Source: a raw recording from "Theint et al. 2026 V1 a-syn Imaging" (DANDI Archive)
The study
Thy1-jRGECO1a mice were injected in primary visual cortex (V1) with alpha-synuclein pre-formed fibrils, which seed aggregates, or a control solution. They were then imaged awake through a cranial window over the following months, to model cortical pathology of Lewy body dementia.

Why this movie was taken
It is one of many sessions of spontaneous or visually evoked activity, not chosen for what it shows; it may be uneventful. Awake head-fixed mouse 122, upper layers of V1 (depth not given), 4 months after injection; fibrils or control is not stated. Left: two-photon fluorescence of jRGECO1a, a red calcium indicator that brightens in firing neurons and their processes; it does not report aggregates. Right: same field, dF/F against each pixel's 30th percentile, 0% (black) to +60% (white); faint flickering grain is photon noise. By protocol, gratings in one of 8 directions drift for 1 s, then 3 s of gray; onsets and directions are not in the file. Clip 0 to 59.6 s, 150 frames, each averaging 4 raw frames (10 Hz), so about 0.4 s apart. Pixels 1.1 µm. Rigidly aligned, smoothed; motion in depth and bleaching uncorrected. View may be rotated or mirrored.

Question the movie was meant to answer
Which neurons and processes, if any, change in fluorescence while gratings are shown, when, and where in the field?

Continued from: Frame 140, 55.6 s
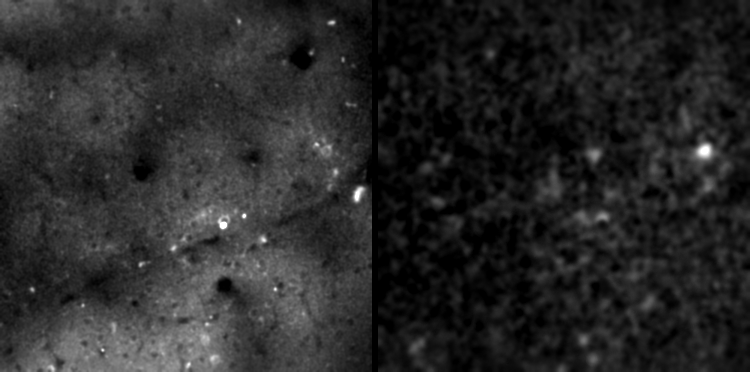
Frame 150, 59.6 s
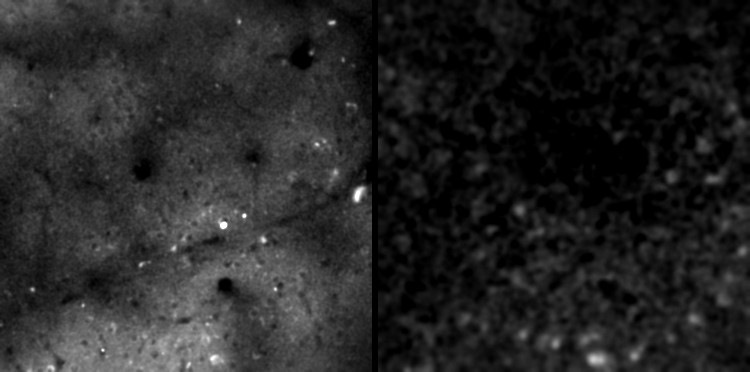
V1 goes through one more collapse and recovery, and several left-side neurons fire as it falls. The right-hand soma bright at 55.6 s is gone by 56.4 s, when a neighbour and several somata above the in-plane vessel on the left stand out. They include most of the row that was active at 23.6 to 24.8 s, 32 s earlier. One just above the vessel strengthens to near the top of the scale at 56.8 s while the neuropil falls, then is gone by 57.6 s. It is the brighter member of the 8 s pair, not the cell active at 52.0 s, and it has fired near 8, 24, 40 and 56 s. That 16 s spacing is four trials, which would suit an orientation-tuned neuron if opposite directions come four trials apart, but the order is unknown.

Neuropil is lowest at 58.0 s. By 58.4 s it recovers above the vessel but not below it, and by 59.6 s the split has reversed. The ring beside the bright body disappears by 56.8 s, is raised from 57.6 to 58.8 s and is lost again, while the body and nearby puncta do not change, so it is probably a neuron with its own calcium transients.

The repeatedly active lower-edge cell tops the scale at 59.2 s, 6 s after its last peak, so it also fires off the 4 s spacing. With whole-field patterns repeating at eight trials, visual drive is now well supported, even though onsets are not in the file.

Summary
Excitatory V1 neurons take up calcium when they spike. jRGECO1a then brightens and fades quickly as the calcium is cleared. In this movie the upper layers fire sparsely, with a changing set of somata active against a neuropil signal that rises and falls across the field. The right-hand soma bright at 10.4 s is bright again at 23.2, 31.2, 34.0 and 47.6 s, and two different left-side cells flare within quieter tissue at 52.0 and 56.8 s. These local events probably reflect spike bursts.

Neuropil rises near 4, 8, 12, 16, 20 and 23.6 s and often near 4 s spacing later, with a clear 4.0 s period over the whole minute. Falls follow about a second after each peak, up to 20% at 9.2, 17.2 and 21.2 s. Some cycles are shallow (24.4 s) or off beat (30.0 s), and smaller rises come near 10, 14, 18 and 34 s. Static puncta keep their brightness and sharpness throughout, so depth shift, tilt, changing light or blood absorption do not explain the cycle. It probably reports real swings in dendritic and axonal activity. Gratings drive strong, reliable neuropil responses in other V1 recordings (PMC5519560).

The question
The movie answers this in large part. The activity is very probably linked to the gratings: neuropil cycles at 4.0 s, the trial length, and the pattern across the field repeats best after 32 s, which is eight trials. Both periods appear in a grating session from another mouse, and neither in a black-screen session from this mouse. The sources are the right-hand group (10.4, 23.2, 31.2, 47.2 to 49.2, 55.6 s), one soma above the in-plane vessel on the left (8.0, 24.0, 40.4, 56.8 s) and a neighbouring one (11.6, 15.2, 20.4, 52.0 s), cells around the left round vessel (14.4, 30.0 s) and a lower-edge cell (including 10.8, 34.8, 38.8, 43.2, 53.2, 59.2 s). A few short streaks may be dendrites. Exact onsets, and which direction each cell prefers, cannot be read without stimulus times, and much firing is off the rhythm. Any effect of fibrils cannot be judged.

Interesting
1. The right-hand soma and its elongated neighbour are bright together at 10.4, 23.2, 31.2 and 48.4 s, often with nearby cells. They may share input as a local ensemble. Confidence is moderate that they recur together, low that they are connected. Longer recordings compared with trial-shuffled data would test this.

2. The neuropil falls below its usual level about a second after its peaks. Inhibition, withdrawn input after the grating, or a change in arousal could cause it; stimuli can also evoke V1 activity through small body movements (PMC9905016). Confidence is high that the dip is not a focus artefact, low for its cause. Stimulus times, running and pupil records and blank trials would separate these.

3. A very bright body beside the in-plane vessel stays constant while an adjoining ring-shaped soma comes and goes, raised at 0.0, 1.6, 51.6 and 58.4 s and dim at 10.4 s with its dark nucleus still in place. The ring is probably a neuron with calcium transients. The body could be sensor or lipofuscin in lysosomes, perhaps in a stressed cell or perivascular macrophage. Confidence is low. Spectral imaging, a z-stack and later staining for lysosomes, macrophages and phosphorylated alpha-synuclein would test this.

